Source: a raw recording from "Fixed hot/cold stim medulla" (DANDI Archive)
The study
Live larval zebrafish were imaged by two-photon microscopy while the water flowing past them was warmed and cooled, to ask how neurons of the medulla represent hot and cold stimuli.

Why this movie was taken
It is one of many optical planes, recorded one after another, each during its own run of the same temperature sequence. This is plane index 4 of fish 62 (5 days post fertilisation, nac -/-; Elavl3-H2B:GCaMP6s), aimed at the medulla; neighbouring regions may be included. The calcium indicator is in neuronal nuclei: each small spot is a nucleus, brighter when its neuron is active. One grey panel, 0-1068 s, 171 frames, each a 6.3 s average, so fast events are blurred. Pixels 0.893 µm. Fixed contrast, light smoothing, no motion or bleaching correction; the focal plane can drift, and the picture may be rotated or mirrored. Approximate temperatures: about 24.7 °C to 39 s; cooling to 20.7 by 86 s; stepped warming to 31.0 by 227 s; cooling from 315 s, reaching 19.4 by 507 s; warming to 23.7 by 554 s and, from 632 s, to 29.7 by 671 s; cooling from 745 s and again from 883 s to 20.4 by 933 s; warming 978-1017 s to 26.2; small changes to the end.

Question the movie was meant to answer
Does the activity of neurons in this plane change with water temperature, and if so, which ones and when?

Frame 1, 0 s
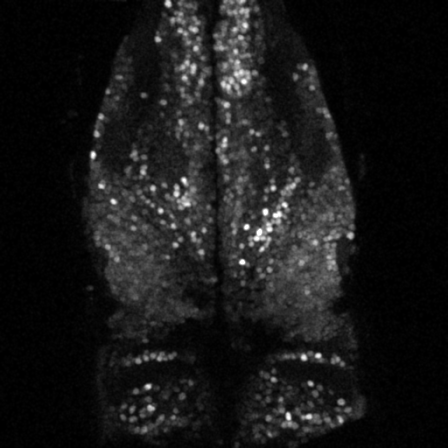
This is the hindbrain of a living five-day-old zebrafish larva, two mirror-image halves divided by a dark midline. The medulla probably narrows toward the spinal cord at the tapering end. The paired fields of nuclei beyond the dark gap at the opposite end are probably midbrain, perhaps optic tectum, and the dim, tightly packed tissue before that gap may be cerebellar granule cells. Dark areas with few nuclei are likely neuropil, where axons and dendrites meet unlabelled.

In larval zebrafish, trigeminal and other somatosensory neurons detect skin temperature and send it to the hindbrain, where earlier work found cells tuned to heating or cooling, some to the level and some to its rate of change. Those signals help set swimming and turning. Firing admits calcium, which reaches the nucleus and brightens GCaMP6s over seconds, so slow drive should show better than single spikes.

The water is now at about 24.7 °C, before the first cooling. Bright nuclei stand out in oblique bands on both sides of the medulla and in a dense cluster beside the midline toward the spinal cord. These may be tonically active cells, or simply express more indicator; one frame cannot separate the two. Left-right differences may reflect a tilted plane. This is the baseline; thermal tuning remains untested.

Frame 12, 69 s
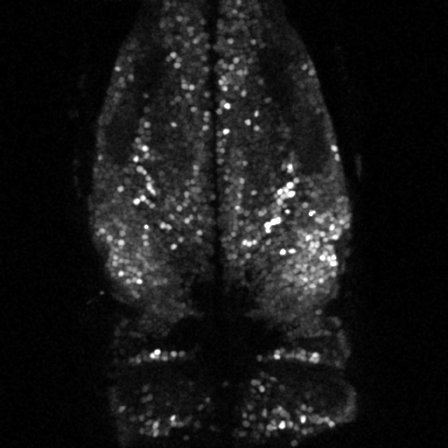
As the water cools from about 24.7 °C toward 20.7 °C, neurons in the lateral rostral hindbrain become more active on both sides. Compared with 44 s, many nuclei in the presumed cerebellar granule fields are brighter at 69 s, most strongly on one side. The oblique chains in the neighbouring medulla brighten more modestly, while the steady nuclei beside the midline barely change. The rise is therefore selective.

A cold signal could reach granule cells through mossy fibres, but these also carry motor information. At 57 s different nuclei fill the plane, and the familiar ones return by 69 s. The fish probably moved and shifted the depth, perhaps in a swim or struggle. The rise may thus reflect cold, movement or both, and some lateral nuclei were already brightening before cooling began. Later coolings must decide.

Correction: the 0 s frame shows another depth, so the midline cluster there is not a baseline; 13–38 s serves better.

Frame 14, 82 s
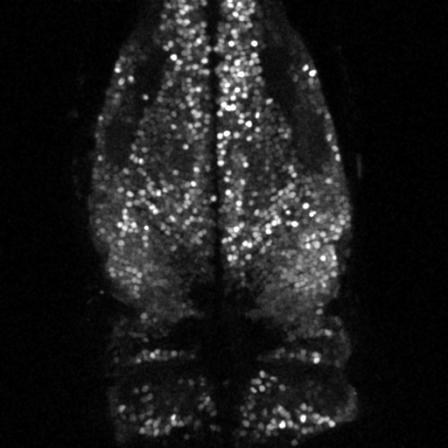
The caudal medulla now shows many more bright nuclei on both sides of the midline, building through 75 and 82 s while the water is still cooling toward 20.7 °C. Neurons recruited by cold, or by motor drive that cold provokes, could explain this, but much of it is probably a change in depth: the oblique chains fade, different nuclei appear among them, and the crowd contains largely the same nuclei as at 57 s.

The presumed midbrain gives a cleaner signal. Nuclei beside its midline rise smoothly from about 50 s and have more than doubled in brightness by 82 s, in fixed positions and without following the abrupt caudal swings at 57-75 s. They were also less bright at 0 s, in another plane. Cooling-driven firing is therefore a better explanation for them than tilt, although a slow local drift cannot be excluded.

Many nuclei in the presumed granule fields look dimmer than at 69 s, but because the plane has changed this is poor evidence that their response is transient.

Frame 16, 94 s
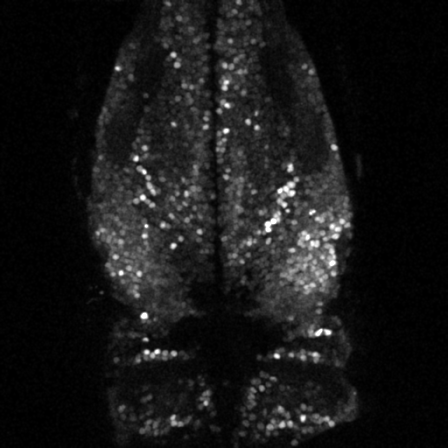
The hindbrain is returning to the optical depth seen before the tilt, so most of the caudal medulla's apparent activity fades as cooling gives way to warming from about 20.7 °C. The oblique chains reappear at 88 s and are bright on both sides by 94 s, while the scattered nuclei that had replaced them vanish. A reversible posture change, perhaps relaxation after a movement, explains this swap better than neurons switching on and off.

Small clusters at the rostral lateral edges of the hindbrain switch on at 88-94 s, most strongly on the side of the brighter chain. Coming just as the plane recovers, they may report movement or arousal, or cold itself.

The medial midbrain nuclei peak at 88 s, as cooling ends, and are already dimmer at 94 s, as expected if falling temperature drives them rather than cold level.

In the presumed granule fields, many nuclei stay bright although cooling has stopped, chiefly on the side that led at 69 s. Sustained cold drive is plausible, but so is motor-related input; the coming warming should help separate them.

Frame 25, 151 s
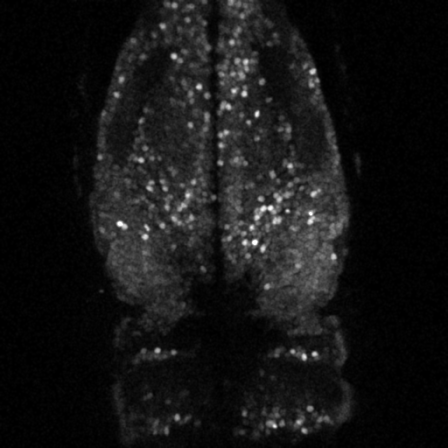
The presumed cerebellar granule cells lose activity as cooling gives way to warming. Their nuclei already dim by 101 s, while the neighbouring oblique chain still holds its pattern, so falling calcium explains this first step better than a depth change. Loss of cold drive fits, and so does decay after a movement.

The medial midbrain nuclei fall steadily from 94 s and are back at their starting level by about 126 s. The decline is smooth although the caudal medulla jumps abruptly in depth at 107 s, so it too is probably falling activity: neurons driven while the water cools, released as it warms.

The rostral lateral clusters fire again at about 119-126 s, strongest on the brighter-chain side, with the water near 24 °C and warming over. They again follow a jump, so movement or arousal fits better than cold.

At 132 s the tissue blurs as if the fish moved, and by 151 s different nuclei fill the medulla and the granule fields look dim. This last change is probably largely depth, so it is not evidence for warmth-activated neurons.

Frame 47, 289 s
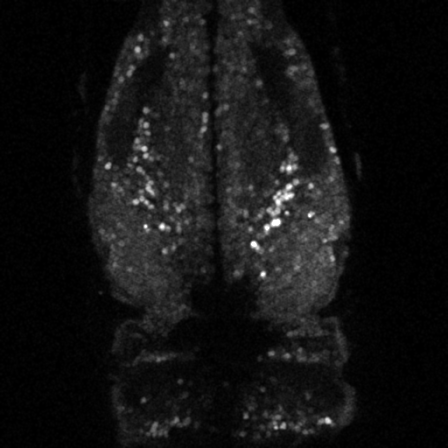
A scattered set of neurons switches on only once the water passes about 30 °C. Several nuclei along the caudal lateral edges of the medulla, in the lateral hindbrain wall on both sides and at the medial border of one granule field are at baseline at 176-205 s, near 28 °C, rise at about 230-245 s and stay bright to 289 s. Around one, on the lateral edge beside the stronger chain, the neighbouring nuclei hold almost exactly the same pattern, so warmth-driven firing explains it better than depth. For others the surroundings change too, so drift may help.

The medulla has meanwhile settled near its earlier depth: the oblique chains return by 176 s, partly give way at 195 and 220 s, and are steady from 245 s.

The presumed granule cells do the reverse. Many are still bright at 176 s, chiefly opposite the stronger chain, though the water is already near 28 °C, which is hard to reconcile with a simple cold signal. By 264 s both fields are quiet with the chains in view, so low activity in sustained warmth is likely. The paramedian nuclei also fade, through warmth or depth.

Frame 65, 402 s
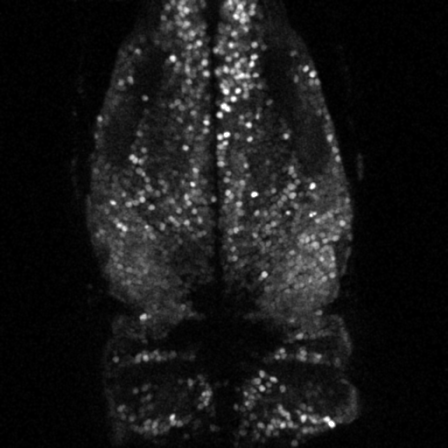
Neurons beside the midline of the presumed midbrain become steadily more active as the water cools from about 31 °C. They rise from baseline at 308 s, double by 345-352 s and nearly double again by 402 s, keeping their places, and are largely the same cells that rose in the first cooling. The climb is smooth while the medulla shifts, so cooling-driven firing fits better than newly exposed tissue. On the weaker-chain side, the rostral lateral cluster also brightens from about 327 s.

The warm-active neurons at the medullary edges fade, some at once and others only after 350-400 s, as expected when heat drive is withdrawn and nuclear calcium clears slowly.

The caudal medulla becomes crowded from 327 s, first on one side, while the stronger chain loses its familiar cells. A gradual shift in depth explains much of this, but the crowd resembles that of the first cooling far more than the one at 151 s, so cold recruitment may add to it.

The presumed granule fields brighten clearly only from about 389 s, near 24 °C, mostly beside the stronger chain. Movement or cold-enhanced indicator fluorescence could contribute.

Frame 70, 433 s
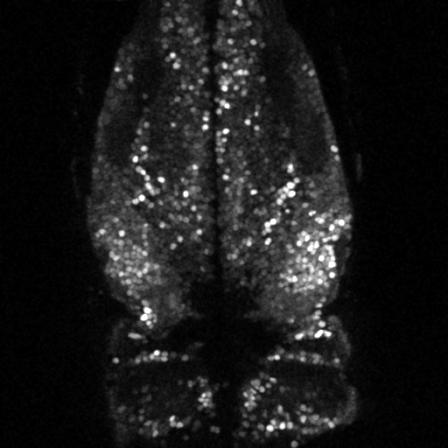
Many presumed cerebellar granule cells become strongly active on both sides as the water keeps cooling from about 31 °C, most of all on the side of the brighter chain. They brighten by 408 and 415 s, dip at 421 s, then are bright again at 427-433 s.

Depth still swings: the caudal medulla thins by 415 s, crowds again at 421 s and thins once more as the oblique chains return. Yet the granule fields outshine 402 s even at 421 s, when the caudal pattern is similar, and are bright at 433 s with the chains in view, whereas in sustained warmth at 289 s the chains were bright and the fields quiet. Real activation is therefore likely. Cold, falling temperature or movement-linked mossy-fibre input could drive it.

The medial midbrain nuclei reach their peak at 421 s, just as fast cooling ends near 21 °C, and barely register the depth swings.

The rostral lateral clusters light up on both sides by 427-433 s, again as the plane recovers from a swing. The fading caudal crowd suggests that much of its growth was depth.

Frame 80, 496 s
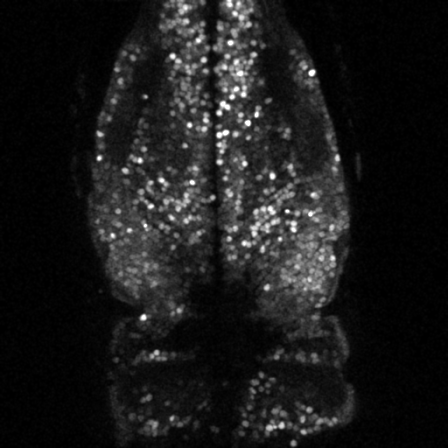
The granule-field neurons stay active as the water drifts slowly toward its coldest, about 19.4 °C, while the hindbrain keeps shifting in depth. The caudal medulla crowds and the chains fade at 446 s, partly reverse by 452 s, swap again at 465 s, return clearly at 477-484 s, blur at 490 s and are lost once more by 496 s. Such repeated, reversible exchanges suggest bouts of movement or posture change, perhaps provoked by cold, rather than hundreds of neurons switching together.

At 477-484 s the medulla closely matches 433 s, and the granule fields are still bright, strongest beside the brighter chain. Activity thus lasts tens of seconds in cold, though repeated movement could sustain it. Their dimness at 496 s may be a brief dip or depth.

The medial midbrain nuclei behave differently: they lose more than half their brightness between 433 and 471 s although the water is still getting colder. Neurons that follow the rate of cooling, or that adapt to steady cold, would do this. The rostral lateral cluster fades on the stronger-chain side but rebounds on the other at 477-484 s.

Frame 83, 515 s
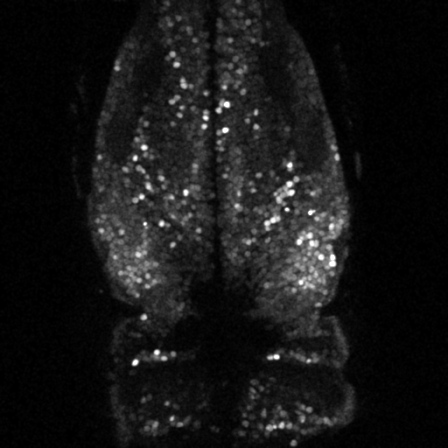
The hindbrain glides back to its earlier depth as the water reaches its coldest point and starts to warm, and the presumed granule cells are again strongly active. The caudal crowd thins stepwise from 503 to 515 s while the chains sharpen, a smooth return that suggests posture relaxing after a movement. A few nuclei beside the midline keep their places and brightness throughout, but their neighbours fade, so falling activity may add to the depth change.

Granule cells beside the brighter chain are already bright by 503 s, before the depth has fully returned; the opposite field follows by 509-515 s. Sustained cold drive or movement-related mossy-fibre input could keep them active, and warming is too recent to separate these.

In the narrow row of nuclei between hindbrain and midbrain, several cells brighten on both sides, perhaps sharing this drive. The medial midbrain nuclei instead keep dimming, continuing the decline that began when fast cooling ended, so in these coldest seconds the two groups part: granule activity follows cold level better, midbrain activity the rate of cooling.

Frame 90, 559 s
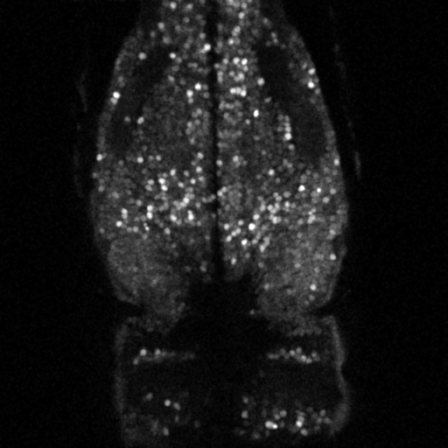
The presumed cerebellar granule cells become less active as the water warms from about 19.4 °C toward 23.7 °C. They are still bright at 521 s. By 547 s, with the oblique chain and several nuclei beside the midline back in view, both fields are dimmer than at 515 s. This fits withdrawal of cold drive, as in the earlier warming, or motor-related input fading. The depth match is imperfect, because the chain has a different mix of cells, so tilt may exaggerate the fall.

The medial midbrain nuclei reach baseline by about 540 s and, unlike the caudal medulla, do not reappear with the jumps described next, so their loss is probably true silence during warming.

The hindbrain jumps in depth twice, at 528 s and again at 559 s after slight blurring at 553 s, which suggests movement or abrupt posture change. The caudal nuclei at 559 s are largely those seen at 151 s, supporting a reversible swap to the same plane. The rostral medullary band is bright at 559 s, but such a swap explains this without any change in firing; it is not evidence of warm tuning.

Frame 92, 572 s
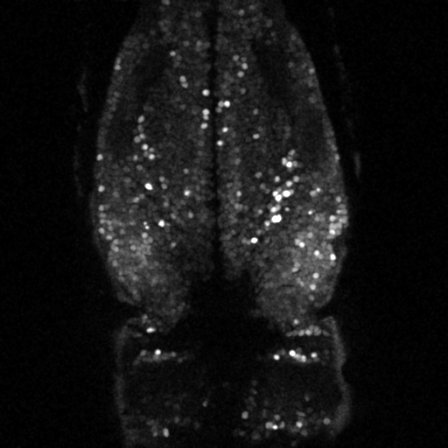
The hindbrain returns to its earlier depth while the water holds near 23.7 °C. The crowded caudal medulla thins at 565 s and is sparse by 572 s, while the oblique chain reappears and sharply defined nuclei emerge beside the midline. Different nuclei replacing one another in the same tissue fit relaxation from the jump at 559 s better than coordinated firing; most of the rostral medullary band vanishes with it.

The presumed granule fields regain brightness by 565-572 s, but only to the level they had at 547-553 s, before the jump. Recovery of the plane explains this, and the movement, if that is what it was, left no clear extra granule activity.

The rostral lateral edge of the hindbrain on the stronger-chain side is different: a cluster there, quiet before the jump, lights up at 572 s, with a weaker partner opposite. Without fresh cooling, movement or arousal is the likelier drive, though tilt could add. The medial midbrain nuclei stay dark, so a jump alone does not activate them.

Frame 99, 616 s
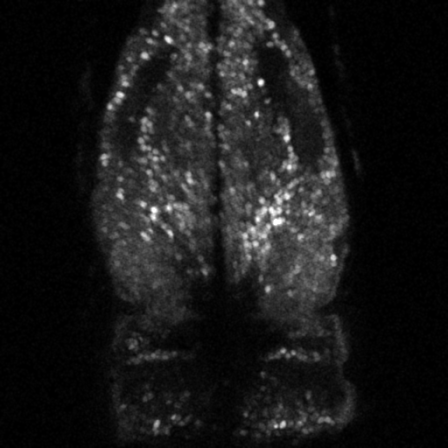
The medulla holds one depth for a few frames, then moves sharply before the next warming. With the water near 23.7-24.5 °C, the caudal nuclei exchange at 578-584 s and the earlier pattern returns at 591-603 s. In that matched plane the presumed granule cells are only slightly dimmer than at 572 s, by roughly 6%, as would fit the slow rise in temperature or small residual depth differences. The rostral lateral cluster, in contrast, has gone quiet again by 584-591 s, so its activity was a transient of about 10-20 s, more like a response to the movement than a report of water temperature.

One neuron between the weaker chain and the midline brightens and stays bright at 591-603 s while its paramedian neighbours change less, a better candidate for real firing.

At 609 s the caudal nuclei smear, and by 616 s many different nuclei crowd the medulla, some stretched into streaks. The fish probably moved, so the crowd is mostly new depth, and it precedes warming, so it cannot be a response to that step. The medial midbrain nuclei stay dim throughout.

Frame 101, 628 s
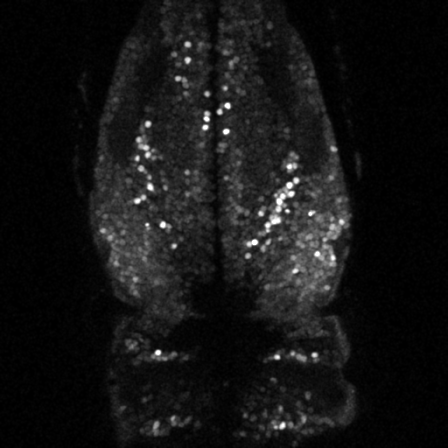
The hindbrain relaxes back to its earlier depth just before the next warming, with the water still near 24.7 °C. Most of the return is complete by 622 s: the caudal crowd vanishes, and the oblique chains and the compact paramedian group reappear. Those paramedian nuclei then stay bright to 628 s. They had been dim in the earlier warm hold, so their firing may depend on temperature, although the depth change prevents a firm reading here.

Nuclei in the presumed granule fields stand out again, but compared with 591-603 s, when the chains were also in view, the fields as a whole are only about 5% brighter. A few cells on the lateral edge opposite the stronger chain flash at 622 s. This is weak evidence for movement-linked drive: even a jump this abrupt leaves the fields close to where they were at the same temperature.

Several nuclei in the rows between hindbrain and midbrain brighten on both sides, while the medial midbrain nuclei remain dim, as expected without cooling. This sets the state before warming.

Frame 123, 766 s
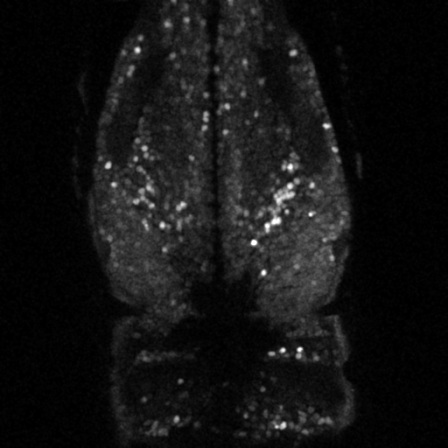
The presumed cerebellar granule cells fall quiet as the water warms to 29.7 °C and stay quiet through the warm hold. Scattered nuclei are still bright at 653 s, but both fields are largely dim by 672 s while much of the chain beside them keeps its pattern, so lower activity in sustained warmth, as at 289 s, is better supported. A calmer fish sending less motor-related input could add to it. The paramedian group also fades by 653-672 s, as in the first warm hold.

The warm-active neurons return. Nuclei along the caudal lateral edges and in the lateral hindbrain wall, bright at 239-310 s and near baseline since, rise again at about 690-705 s, once the water has been close to 30 °C for some 20 s or more, and are bright on both sides by 722-766 s. Repetition in the same cells makes warmth-driven activity likely. One on the lateral edge beside the stronger chain rises while its neighbours hold still, so drift cannot explain it; for others drift may contribute.

Twenty seconds into cooling the granule fields have not responded, but medial midbrain nuclei begin to rise by 766 s, and several nuclei in one hindbrain-midbrain row brighten.

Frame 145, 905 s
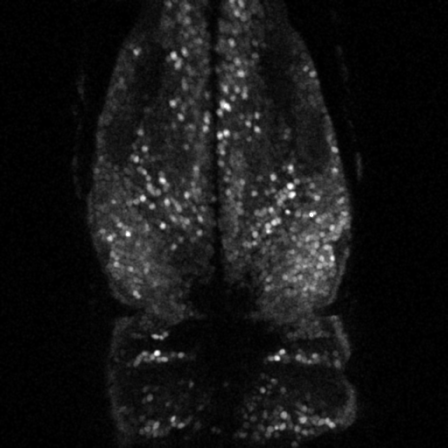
Neurons beside the midline of the presumed midbrain respond to this cooling as in the first two. They climb from about 766 s to a peak at 823 s, exactly as fast cooling ends, at only 25.8 °C, then fade by 860 s although the water still drifts colder. The hindbrain plane is nearly steady from 829 s, so this decline is probably real and points to the rate of cooling rather than cold level.

At 816-829 s the rostral lateral clusters flare on both sides, just after the caudal cell exchange and blur at 792-810 s, and are quiet by 848 s. A brief drive linked to that movement fits.

The presumed granule cells recover more slowly. The field beside the stronger chain is brighter from 816 s and stays so in the steady plane; the opposite field remains at its warm level until about 873 s and becomes bright by 892-898 s, during the second cooling. Cooler-temperature drive outlasting any single movement gains support.

The warm-active lateral nuclei fade, mostly by 780-816 s, and the paramedian nuclei are bright again by 823 s. By 905 s the caudal crowd partly returns, so depth is shifting once more.

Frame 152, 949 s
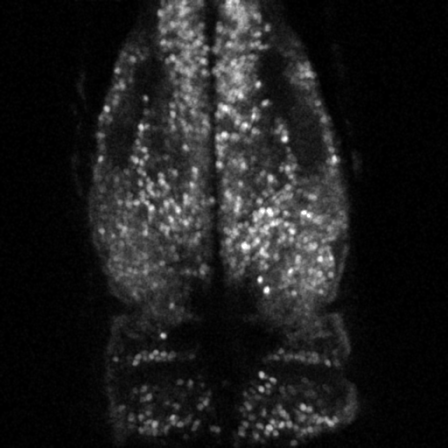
The presumed cerebellar granule cells reach strong activity on both sides as the water approaches its coldest, about 20.4 °C, although the hindbrain jumps in depth before and after. At 911 s a caudal crowd replaces the chains and the granule fields look dim. By 917 s the field on the stronger-chain side is already bright while much of that crowd remains, so depth alone explains the rise poorly. Both fields are vivid at 923-936 s with the chains sharply back. Another rise late in cooling supports cold-related drive; it again follows a jump, so movement-linked mossy-fibre input may add to it.

The medial midbrain nuclei rise once more, roughly doubling from 892 to 930-936 s, and they keep brightening to 949 s.

From 942 s nuclei stretch and blur, and by 949 s others crowd the medulla. Fast cooling has ended, so this is probably movement rather than mass cold recruitment; the granule fields' dimming is equally uncertain. Nuclei along the caudal lateral edges appear bright in this blurred plane, but the particular cells that were active in both warm holds remain near baseline.

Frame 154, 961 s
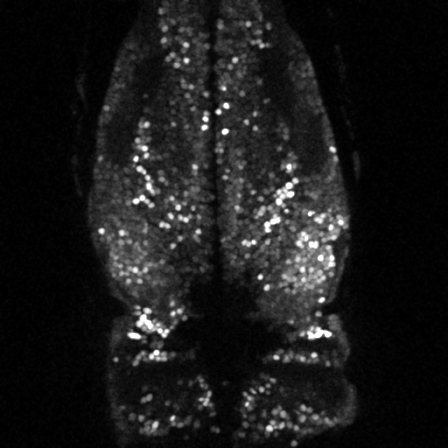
The hindbrain relaxes back to its earlier depth in cold water, near 20 °C, and strong bilateral activity appears at its rostral lateral edges. The caudal crowd thins through 955 s and is sparse by 961 s, while the oblique chains and paramedian nuclei return, again fitting movement or posture change rather than mass firing.

The presumed granule fields are bright by 955 s, strongest beside the stronger chain. Two nuclei at that field's medial edge stay visible throughout, so depth may not explain the whole rise. With cooling over, activity here fits cold level or movement-linked mossy-fibre input better than cooling rate.

The rostral lateral clusters come on in steps: a few nuclei on the weaker-chain side at 955 s, then many on both sides by 961 s. They last flared at 823-829 s, near 25.8 °C, and earlier at 88-94, 119-126 and 427-433 s, each time soon after a depth swing, so brief movement- or arousal-related drive fits them better than cold alone.

The medial midbrain nuclei are still climbing although fast cooling ended near 933 s, so cooling rate cannot be their only drive.

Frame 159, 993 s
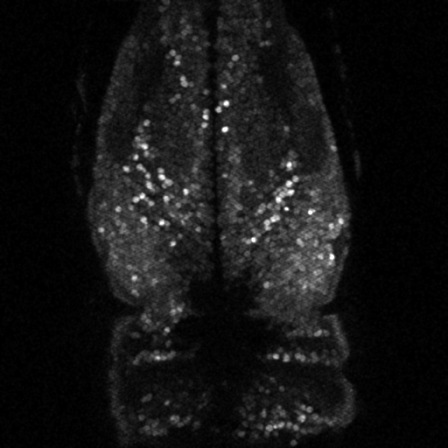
The strong activity at the rostral lateral edges of the hindbrain, in the medial midbrain and in the presumed cerebellar granule fields dies away as the water turns from cold to warming. The rostral clusters are most vivid at 961-974 s, shrink by 980 s and are nearly quiet by 993 s. Several of their nuclei dim in place, as expected for falling calcium. Both granule fields fade over the same seconds, while the four nuclei beside the medullary midline stay bright.

The medial midbrain nuclei peak at about 967 s and lose most of their brightness by 993 s. They also fell when earlier coolings gave way to warming, so loss of cold drive probably contributes here too.

Warming starts at about 978 s, so the first dimming is nearly too early to be caused by it. Decay of movement-linked drive after 942-949 s fits the onset, and loss of cold drive may deepen the fall. Slow drift also contributes, since the weaker chain gains different nuclei by 986-993 s.

The nearby nuclear row across the hindbrain-midbrain gap remains fairly bright, which weakens the idea that it shares the granule cells' drive.

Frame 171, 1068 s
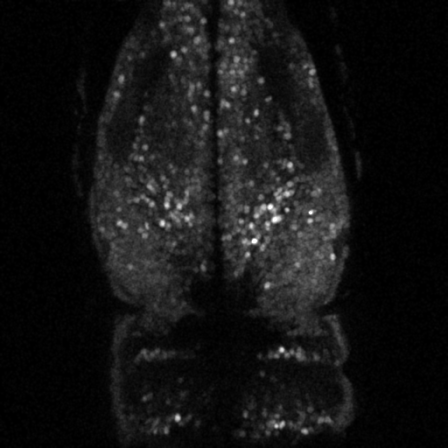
The presumed cerebellar granule cells stay mostly quiet through the final warming and the minute after it, near 26 °C. Both fields are dim by 1005-1018 s while the stronger oblique chain holds its pattern, so falling calcium is likely. Loss of cold drive fits, as does decay of movement-linked input that began before warming. Granule nuclei beside that chain recover slightly from 1036 s and more clearly at 1055 s, during a slight cooling of about 1 °C.

The neurons active in both warm holds stay near baseline, and so does the medial midbrain. Water at 26.5 °C is evidently too cool for the first group, which came on only near 30-31 °C, and too steady or too warm for the second.

One paramedian nucleus dims between 1005 and 1018 s while its neighbours change little, and between the weaker chain and midline one nucleus emerges by 1018 s as the one beside it fades. Warming may influence these cells, but small drift could too.

Caudal nuclei accumulate from 1030 s and crowd both sides by 1068 s as the chains change cells, so depth has shifted again. Across the run, granule fields, medial midbrain and a few warm-active cells are the best temperature candidates.

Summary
Larval zebrafish sense water temperature through trigeminal and other somatosensory neurons, and their brains contain neurons that combine temperature with movement (PMC12151342). Here nuclear GCaMP6s reports firing over seconds. The presumed cerebellar granule cells are most active in cold water (69-94, 408-521, 917-974 s), intermediate near 24 °C and quiet in sustained warmth (264-345, 672-790 s). Nuclei beside the midline of the presumed midbrain instead rise smoothly during each fast cooling and fade in slow drift, steady cold or warming. A few nuclei at the edges of the hindbrain light up only near 30-31 °C, in both warm holds. Clusters at the rostral lateral edges flare for about 10-30 s (88-94, 119-126, 427-440, 572-578, 816-829, 961-980 s), usually soon after a depth swing, so movement or arousal may drive them. The oblique medullary chains are bright in both warm and cold water whenever their plane is in view. Crowds of caudal medullary nuclei come and go as the hindbrain changes depth; those at 151, 559 and 1068 s resemble one another, those at 82, 402 and 911 s another set, so a cold contribution to the latter remains possible.

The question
Yes, with limits. Three groups follow temperature. Granule fields: with the chains in view, their contrast more than halves from below 21.5 °C to above 29 °C, in steps through the range. The chains do not dim this way, so a direct effect of cold on the indicator is unlikely to be the whole cause. After jumps at steady temperature (559, 616 s) they return to within about 5% of their earlier level, which argues against movement as the main drive; their activity at 176 s, near 28 °C, remains an exception. Medial midbrain: peaks at 88, 421 and 823 s, as each fast cooling ends, even at 25.8 °C; the fourth, at 967 s, comes late. Warm-active cells: about ten of some 500 nuclei, rising at 230-245 and mostly 690-705 s. In the medulla proper the evidence is thinner. Some warm-active cells lie along its caudal lateral edges, and paramedian nuclei fade in both warm holds, but depth affects many of them. Movement was not measured.

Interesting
First, the medial midbrain seems to follow the rate of cooling, while the granule fields follow cold level: between 433 and 471 s the midbrain nuclei lose half their brightness in ever colder water, while the granule cells stay bright. Confidence is moderate. Ramps of different speed between the same temperatures would test this.

Second, the granule cells' graded, lasting activity resembles their tonic, graded responses to light in other work (PMC11255392), so they may supply the cerebellum with thermal context. Confidence is moderate. Repeating the sequence in paralysed fish with fictive swimming recorded would remove movement.

Third, the warm-active neurons stay silent at 28 °C and at 26.5 °C but respond near 30 °C, suggesting a heat threshold. One on the lateral edge rises while its neighbours hold their pattern; others could be helped by drift. Confidence is moderate for that cell and lower for the group. Small warming steps with an activity-independent nuclear marker, imaged as a volume, would settle it.

